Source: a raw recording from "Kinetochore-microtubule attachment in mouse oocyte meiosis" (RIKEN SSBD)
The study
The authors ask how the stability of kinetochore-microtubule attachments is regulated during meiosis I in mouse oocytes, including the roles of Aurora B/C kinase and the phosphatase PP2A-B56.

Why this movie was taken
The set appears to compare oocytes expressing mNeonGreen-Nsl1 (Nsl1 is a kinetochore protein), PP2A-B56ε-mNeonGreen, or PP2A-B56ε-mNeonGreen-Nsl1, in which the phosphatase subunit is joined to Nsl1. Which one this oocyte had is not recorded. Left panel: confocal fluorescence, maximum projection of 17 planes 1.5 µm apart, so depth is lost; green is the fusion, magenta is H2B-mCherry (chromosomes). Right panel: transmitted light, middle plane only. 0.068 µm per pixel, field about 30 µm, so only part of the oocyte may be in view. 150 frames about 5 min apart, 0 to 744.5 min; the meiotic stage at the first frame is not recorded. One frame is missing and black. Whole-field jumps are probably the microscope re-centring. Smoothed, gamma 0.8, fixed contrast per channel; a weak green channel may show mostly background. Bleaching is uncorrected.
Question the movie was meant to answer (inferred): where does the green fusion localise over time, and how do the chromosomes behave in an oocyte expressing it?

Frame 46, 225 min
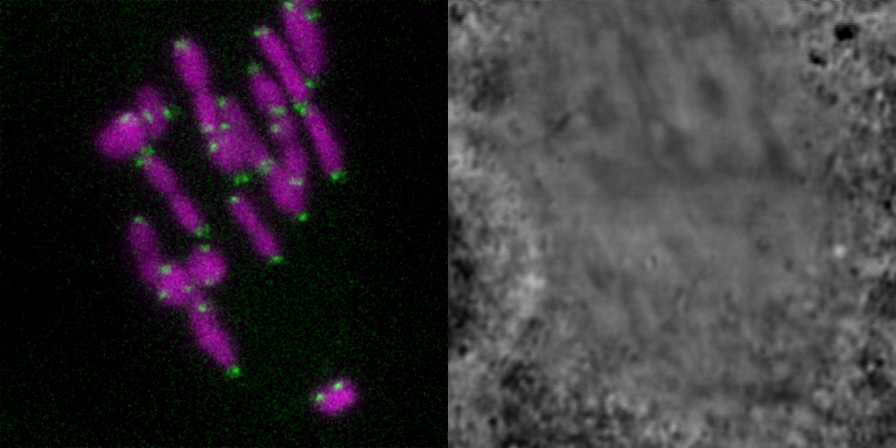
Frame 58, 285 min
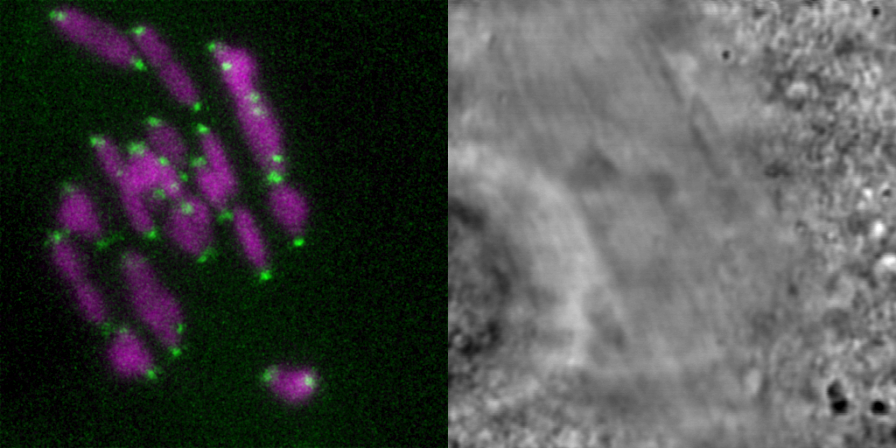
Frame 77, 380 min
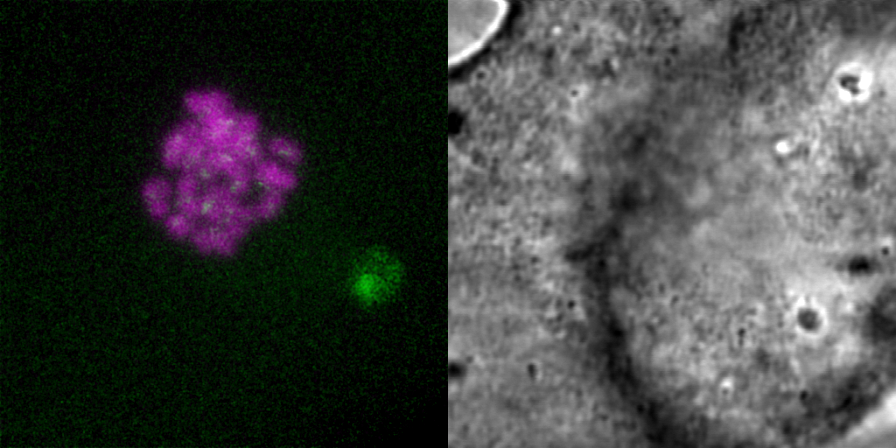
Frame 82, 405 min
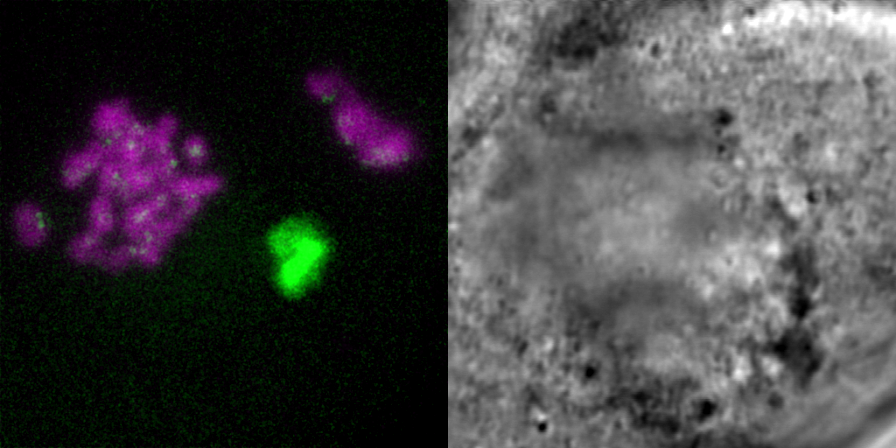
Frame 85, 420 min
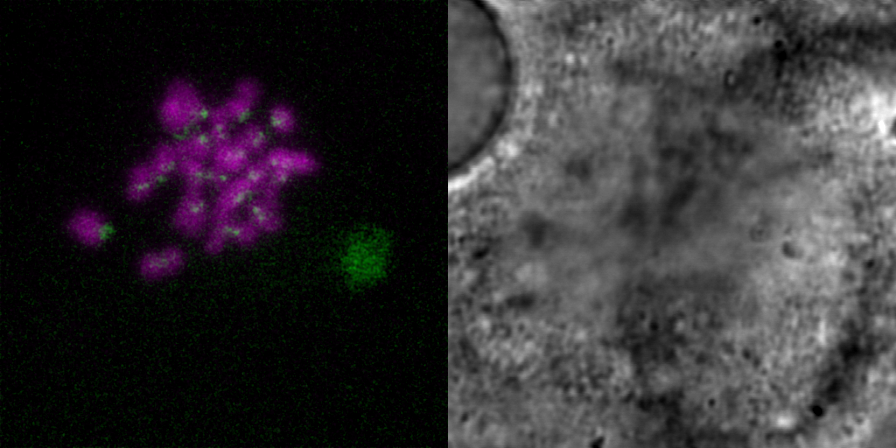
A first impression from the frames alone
Anaphase I starts while bi-oriented-looking bivalents still lie well off the band. Frames: from about 225 min most bivalents are stretched along one axis with fusion puncta at both tips, yet they spread over up to about 25 µm. At 315 min a broad band has formed with two bivalents outside it, one still outside at 325 min. Homologues are apart by 330 min, about 5 h after germinal vesicle breakdown. Established: early stable attachments can satisfy the spindle checkpoint without congression, and PP2A-B56 opposes Aurora B/C destabilisation. Inference: attachments were stabilised before position was corrected, so orientation and congression came apart. The construct is unknown, so the fusion cannot be named as the cause.

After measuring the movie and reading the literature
Egg divided with two chromosome pairs off-centre
In one mouse egg cell of three seen to divide, the first meiotic division began while one stretched chromosome pair still sat about 16 micrometres from the main group and a second had only just touched its edge, which fits the known tolerance of the mouse egg's division checkpoint for off-centre chromosomes, though attachment was not tested.

In meiosis I each of the mouse oocyte's 20 bivalents is normally stretched between the poles near the equator. Here, in 1 of 3 oocytes seen to divide, two bivalents were off the band as anaphase began. The tests that would show why (checkpoint proteins, cold-stable microtubules, the construct, the z-stack) cannot be run on this file, so the cause is untested.

Measured along the spindle axis against the rest of the chromatin, bivalent A lay 14 um out at 295 min and about 16 um out from 305 to 325 min; three alternative references agree within about 1 um. Bivalent B lay 9 to 11 um out until its lower end touched the band at 320-325 min. Homologues were separating at 330 min and formed two groups at 335, about 5.0 h after germinal vesicle breakdown. B was already two-lobed at 320-325 min, so it may have been in earliest anaphase; A was far out well before.

Maximum projection cannot have made this: it only shortens distances. Stage jumps cannot, since positions are relative. A's apparent outward drift of 2-3 um may partly be the band moving.

A third bivalent, on the other side, came in from +18.5 um at 265 min to +5 or +6 um by 310, so congression still worked while A did not approach. Alignment was loose altogether: at 325 min another object sat at +7.5 um.

The outliers carry puncta at both tips and are at least as long (6.0-7.6 um) as isolated bivalents in or near the band (3.3-6.0 um). That fits attachment at both ends but does not prove it. The likeliest reading is ordinary for this cell type: opened papers say several misaligned bivalents have no impact on meiosis I timing and that the checkpoint response to a few is weak. One opened paper argues the contrary, that a single bivalent can hold the checkpoint. A could also have carried a wrong attachment, and the fate of its homologues was not resolved.

The reader's inference that attachment outran position is reasonable but unproven. The fusion's role cannot be judged. The other movies give 0 of 3 repeats but weak tests: one never divided, after its outlier had joined the plate, and two divided in near-polar view.

The source paper was not readable beyond its abstract; Figure S5E and its caption were not seen. The nearest opened work is PMC5665484. What is left as new is one measured example in a fusion-expressing oocyte. Decoding the constructs and scoring 3D alignment at the last pre-anaphase frame would decide.

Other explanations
1. The fusion (PP2A-B56 tethered by Nsl1, or Nsl1 or B56 overexpression) fixed attachments early and let anaphase start before congression. For: A stays 14-16 um out while another bivalent moves in; about 5.0 h is the earliest of three dividing oocytes (about 5.3 and 6.1 h). Against: construct unknown; the 5.0 and 5.3 h values differ by less than the 10 min sampling allows to rely on; the one opened oocyte that did not divide shares the same file label. About 0.2 as main cause; compatible with the best explanation.
2. Long or distorted spindle, with a large transmitted-light sphere beside it. For: span 23-30 um. Against: parallel striations and bipolar anaphase. About 0.1 alone.
3. A is not bi-oriented but carries a wrong or lateral attachment below the checkpoint threshold. Not excluded, about 0.25; compatible with the best explanation.
4. Projection artefact. A projection can only shorten distances; long tip-to-tip lengths put the axis near the image plane; plate tilt cannot give 16 um. About 0.02.
5. Field jumps or frame order. Offsets are relative and continuous over nine frames with three references. Under 0.02.
6. Anaphase already under way at 320-325 min, so B's position is not pre-anaphase. Possible for B (two lobes); does not affect A, off the band since before 295 min.

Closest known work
Nearest opened: PMC5665484: several misaligned bivalents have no impact on meiosis I timing, citing Lane 2012, and others for a weak checkpoint. Same: mouse oocyte anaphase despite off-plate bivalents. Differs: no PP2A-B56 or Nsl1 fusion; DNA-damage study. Left as new: one live example with distances, in a fusion-expressing oocyte.
PMC3898714 (opened): meiosis I unaffected by rare achiasmatic or misaligned bivalents. Differs: cohesin and univalents.
PMC12214816 (opened): same group; checkpoint less stringent in oocytes, Cdk1-driven stabilisation lacks specificity for correct attachments, over 5 um from the equator counted as misaligned; A and B exceed this. Differs: MPS1 inhibition.
PMC3816256 (opened): Sgol2 silences the checkpoint through PP2A and Mad2, not dependent on rapid or possibly accurate bi-orientation.
PMC3220673 (opened): counter-view, a single bivalent can hold the checkpoint.
PMC3442912 (tried, not available): Lack of response to unaligned chromosomes in mammalian female gametes. Lane 2012 was searched for and not found; Gui and Homer 2012 was not searched by title; both known only through citations.

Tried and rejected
Whole-array axial SD and isolated-bivalent axes failed as an alignment measure in the two near-polar-view movies (few isolated objects, length/width 1.15-1.5), so they are not evidence of good alignment. Chromosome counts in the egg after division gave roughly 20 with unresolved clusters: no aneuploidy claim. Guessing the construct from localisation (midzone and midbody green in this movie and 150211_L7, not evident in the sampled 150118_L4 frames; brighter nuclear green in 150227_L4 and 150118_L4) was not reliable.
Withdrawn from the first version: that the third bivalent fully joined the plate (it reached 5-6 um, and an object sits at +7.5 um on that side at 325 min), and that A definitely drifted outward.

